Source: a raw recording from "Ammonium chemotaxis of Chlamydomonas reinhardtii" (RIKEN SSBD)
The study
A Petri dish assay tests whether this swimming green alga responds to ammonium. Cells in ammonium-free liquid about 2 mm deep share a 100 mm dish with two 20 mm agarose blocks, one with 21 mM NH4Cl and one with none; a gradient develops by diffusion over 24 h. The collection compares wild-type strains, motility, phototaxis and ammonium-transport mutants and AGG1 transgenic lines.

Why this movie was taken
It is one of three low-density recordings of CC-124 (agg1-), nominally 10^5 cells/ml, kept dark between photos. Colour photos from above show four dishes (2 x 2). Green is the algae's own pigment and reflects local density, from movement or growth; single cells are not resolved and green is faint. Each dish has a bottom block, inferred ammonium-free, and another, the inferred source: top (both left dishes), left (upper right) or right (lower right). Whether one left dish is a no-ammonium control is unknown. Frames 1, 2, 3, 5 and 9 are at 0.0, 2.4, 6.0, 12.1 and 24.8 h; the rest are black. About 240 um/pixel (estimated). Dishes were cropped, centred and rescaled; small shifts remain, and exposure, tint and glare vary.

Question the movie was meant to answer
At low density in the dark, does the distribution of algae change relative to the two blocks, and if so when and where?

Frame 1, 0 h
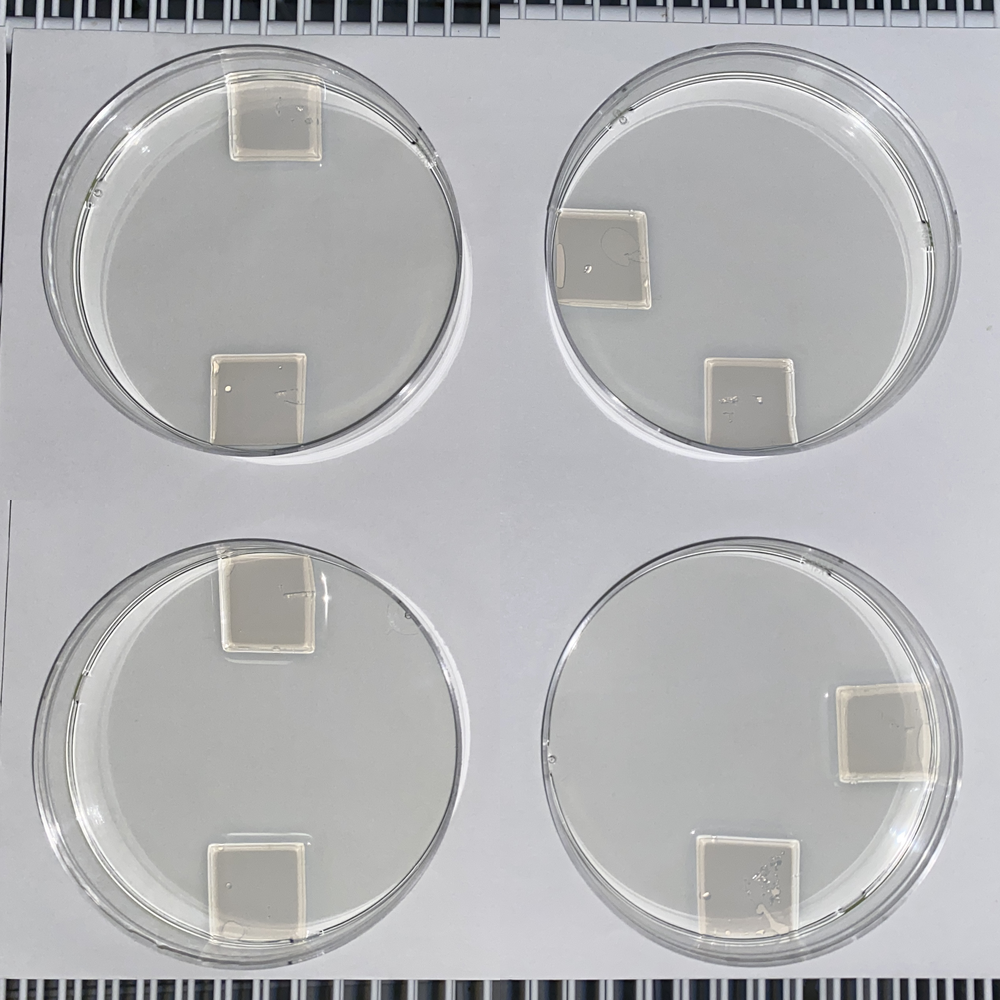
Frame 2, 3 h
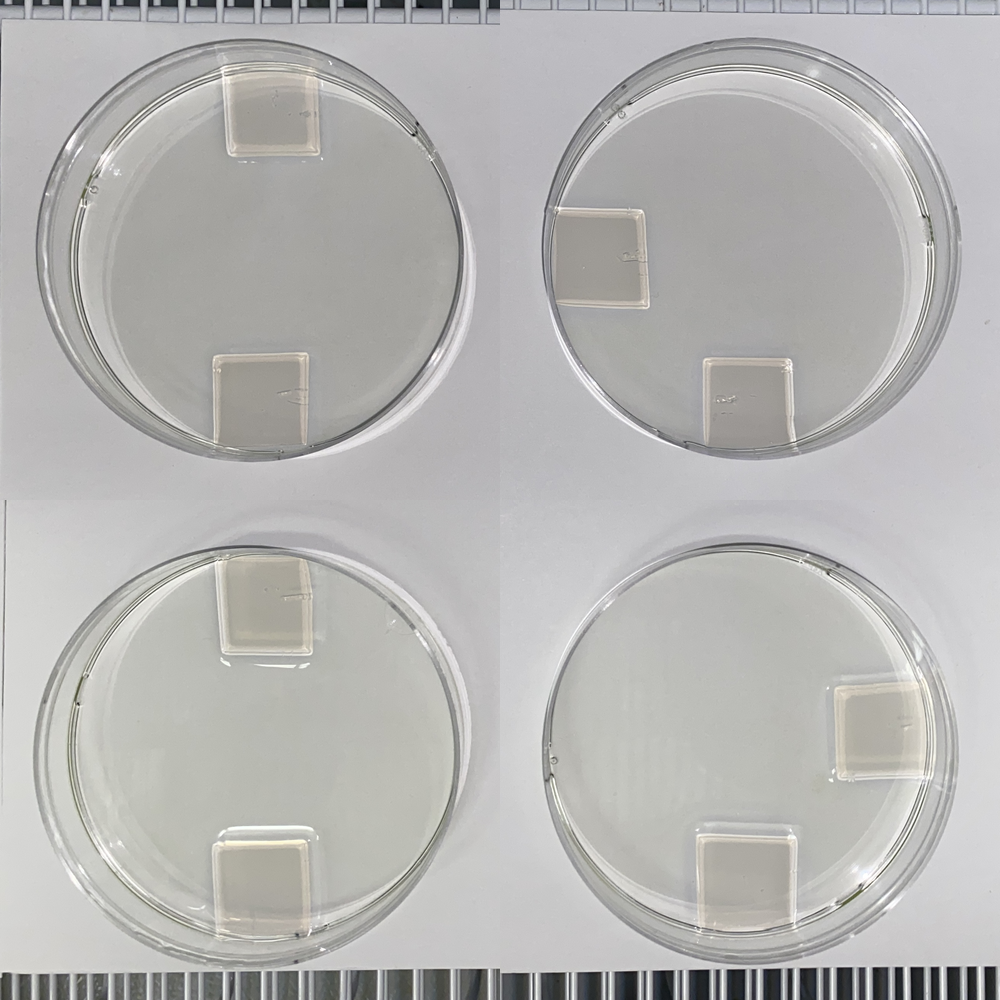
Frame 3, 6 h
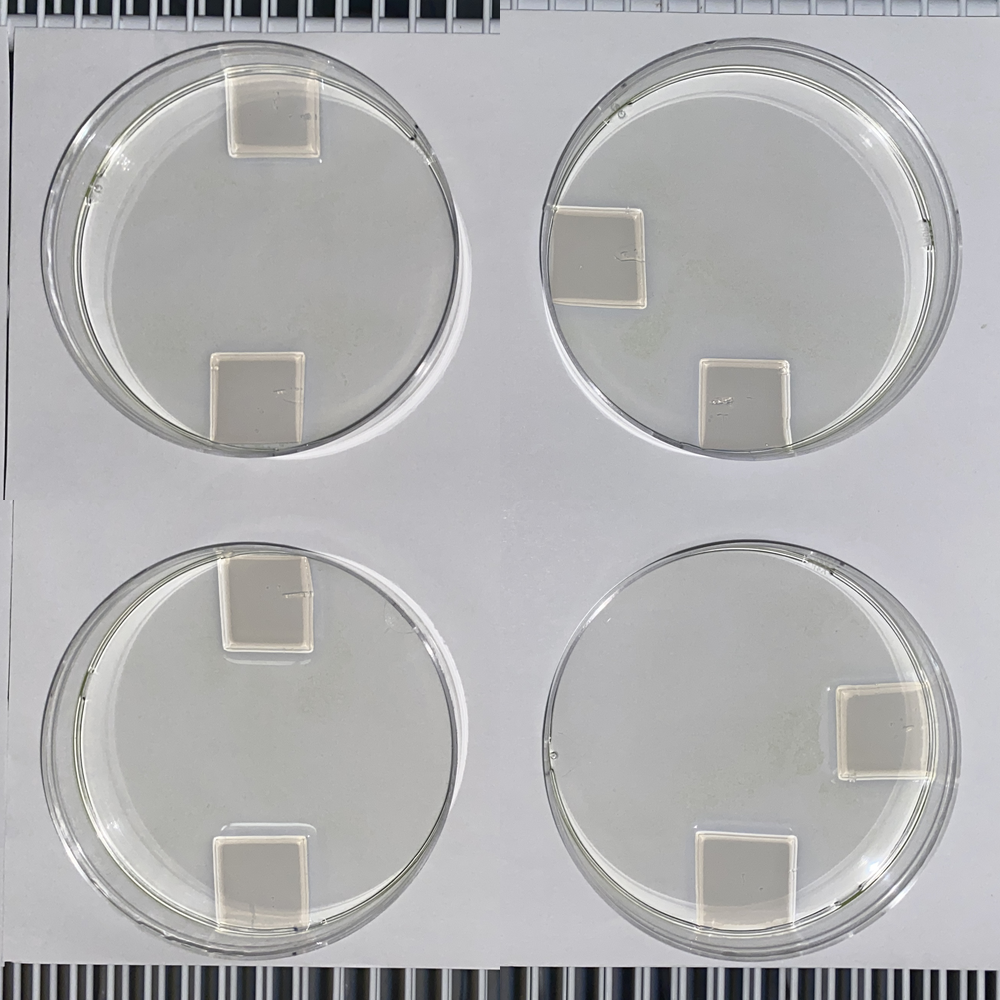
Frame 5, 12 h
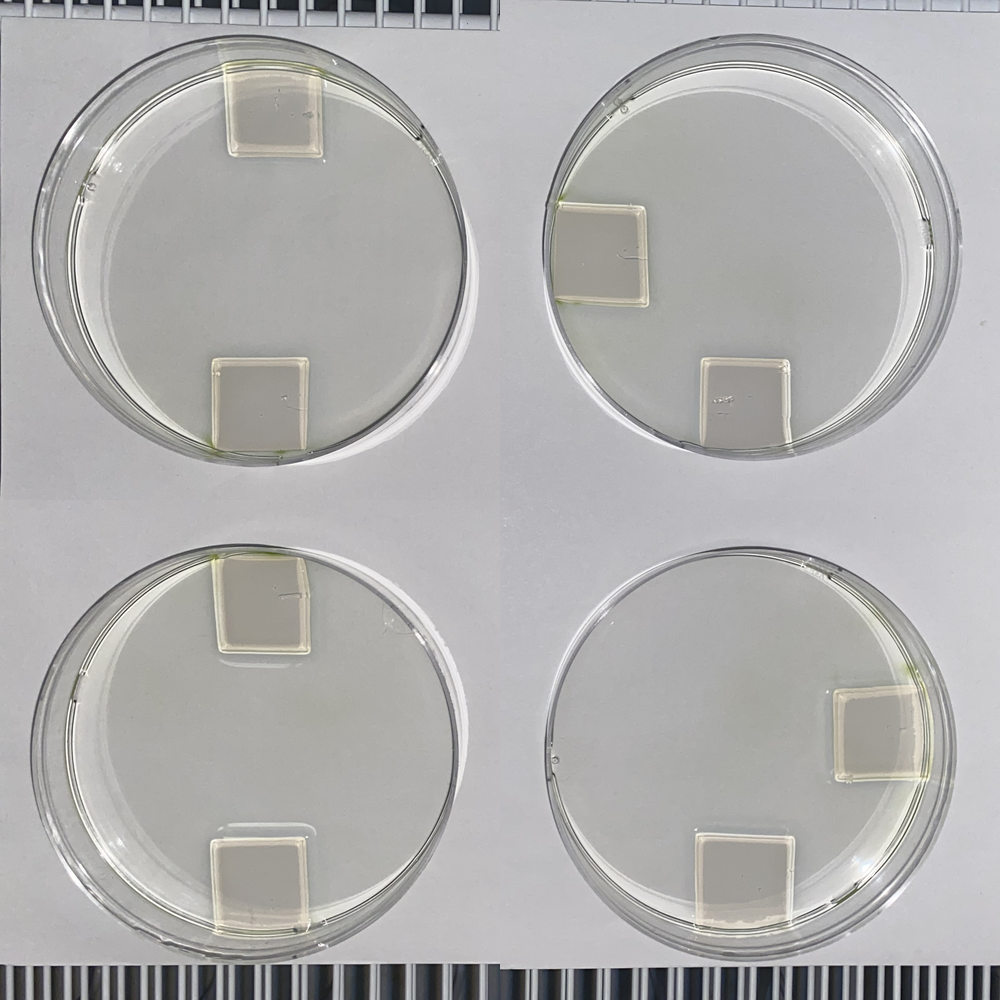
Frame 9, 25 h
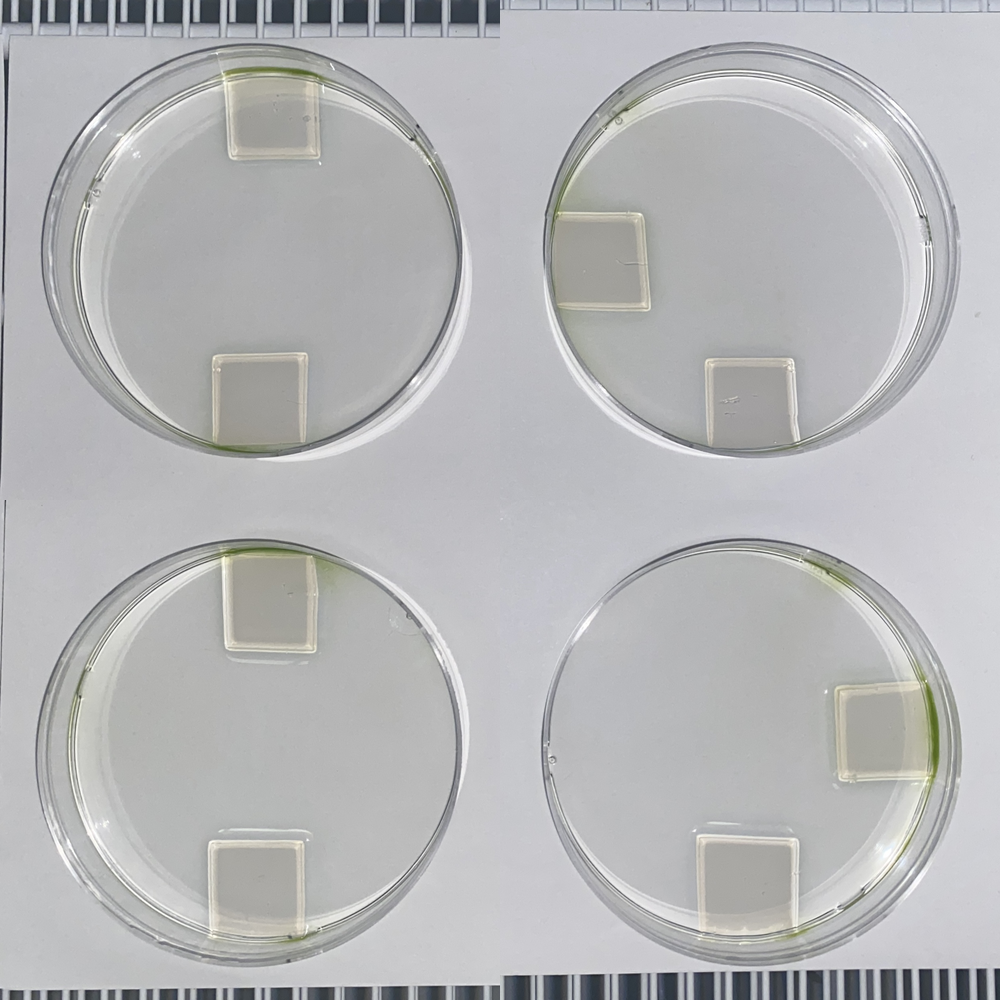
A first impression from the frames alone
Algae gather behind the source, in the gel-wall space, and barely at the source faces that meet open liquid. Seen: at 12 h green marks rim-side corners or edges. At 25 h it forms bands behind the lower-dish sources, while the inner faces carry at most a faint tint. Simple attraction to a leaking block should also mark the inner faces, which meet most of the swimmers. Inference: the narrow liquid lens keeps ammonium concentrated, traps wall-following swimmers, or both. Chemotaxis may become visible here only where geometry retains the cells or the chemical. The paler upper right dish may simply have a different lens.

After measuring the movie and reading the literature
Algae gather behind gel blocks, not in front
In the dark, swimming algae collected on the wall side of 11 of 12 gel blocks thought to release ammonium and hardly at their open faces, but the neighbouring dish wall was sometimes just as green, and one dish layout shows bands behind both blocks, so whether ammonium or shape sets the place is unresolved.

The reader's placement is right, with limits. At 25 h in the main movie, green behind the lower left, upper right and lower right sources sums to 267, 117 and 445, against 1, 11 and 37 at their inner faces. At 12 h it is 81, 39 and 28; at 0 and 6 h essentially nothing. Over three movies, 11 of 12 inferred sources have more green behind than in front. A diffuse patch in open liquid is detected by the same measure, so a similar pile in front would have been seen.

Two results go against a special role for the space behind the source. First, the bare wall: the source arc beats every bare-wall arc of equal length in only 7 of 12 cases, failing in all three upper right dishes and two of three lower right ones. Second, the upper left dish has bands behind both blocks in all three movies, with source-to-bottom ratios of 1.7, 1.1 and 2.1. The article lists three source positions, so this dish may be a no-ammonium control; that is inference. If it is, ammonium is not needed for a band. Elsewhere the case for blank blocks is poor: one of nine exceeds all bare wall, and faintly. Those beside the source could also receive ammonium.

Ammonium still probably matters: lower left source exceeds its bottom block 6- to 10-fold in three of three movies. A diffusion model gives up to twice the concentration behind a source as in front, shrinking to 7% more at 25 h with the article's faster spread. Cells simply climbing to the highest concentration would therefore also gather behind. Retention of ammonium, trapping of swimmers, growth, oxygen and shade are untested.

Could the photographs produce it? Views are oblique, dishes were cropped and rescaled, only five times were kept, and exposure varies. Absence at 0 and 6 h in the same views rules out view alone as the cause, but wall glare, liquid depth and the near wall can change the amounts and may hide the upper right gap. Cells cannot be counted.

The nearest paper opened, PMC10319813, reports dark migration to the source and pools all faces. What remains is where around the block the algae sit, and a two-sided dish that needs its contents identified. Wall preference in Chlamydomonas is known (PMC9683786). I judge a mixture of wall accumulation and ammonium bias most likely, about even odds, and the finding modest: a caution about block placement. The decisive missing datum is what the upper left blocks contained.

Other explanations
A. Climbing to an ammonium maximum behind the source, alone, about 25%. For: lower left 3 of 3; a check. Bottom bands do not simply refute it: the side-source layouts put the blank block nearer the source, and modelled concentration at its back is 0.01-1.3 mM at 12 h and 0.2-1.4 mM at 25 h. Against: upper left bottom band at 12 h if its top block is the only source (model 0-0.4 mM). Also survives if upper left had ammonium in both blocks.
B. Shape, wall-following or meniscus alone, about 15%. For: upper left. Against: lower left 6-10 fold asymmetry in 3 of 3.
C. Oblique-view or path-length effect as sole cause, about 5%: zero at 0 and 6 h in the same views, and bands in well and poorly viewed walls. It can still alter intensities and hide the upper right gap.
D. Growth: about 3-fold possible in 24 h at the published 14.3 h light doubling time; may add, not separable here.
E. Oxygen, leachables from agarose, or negative phototaxis at photography: untested, could contribute to any of the above.

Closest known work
Nearest: PMC10319813 (opened, passages): same assay, strain and probably data; reports migration to the source. Left as new: which face, the neighbouring-wall green, and the two-sided upper left dish.
PMC9683786 (opened, passages): Chlamydomonas in 40-200 um circular traps favours an annulus at the boundary; same organism and wall-following, different scale, no gel or ammonium.
PMC4876399 (opened, passages): sperm concentrate in channel corners; same kind of trapping, different cell and scale.
PMC11621555 (opened, passages): ammonium lane assay with accumulation at the source; cells meet an agarose barrier, no gel-wall gap.
PMC8758135 (abstract only): Chlamydomonas confined between plates, motility inhibited.

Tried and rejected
Bottom-band offset toward the source as wall-guided chemotaxis: lower right +39, +27, +34 px fits, but lower left +37, +32, +42 with source at top and upper right +24, -32, -39 do not.
My earlier idea that the 10/3/20 lower left band weakened, so the trap leaks: strip sum falls 487 to 344, but neighbouring rim rises 0 to 189, so green spread along the wall; withdrawn.
My earlier claim of blank-block bands in 12 of 12: narrowed to 4 of 12 above bare wall. Lower right bottom bands matching the source in both replicates (202 v 195; 189 v 173) are not clean evidence for shape: nearby wall is as green and the block is nearer the source.
Cell share behind blocks: too threshold- and exposure-dependent. No paper on a Chlamydomonas gel-wall gap found.

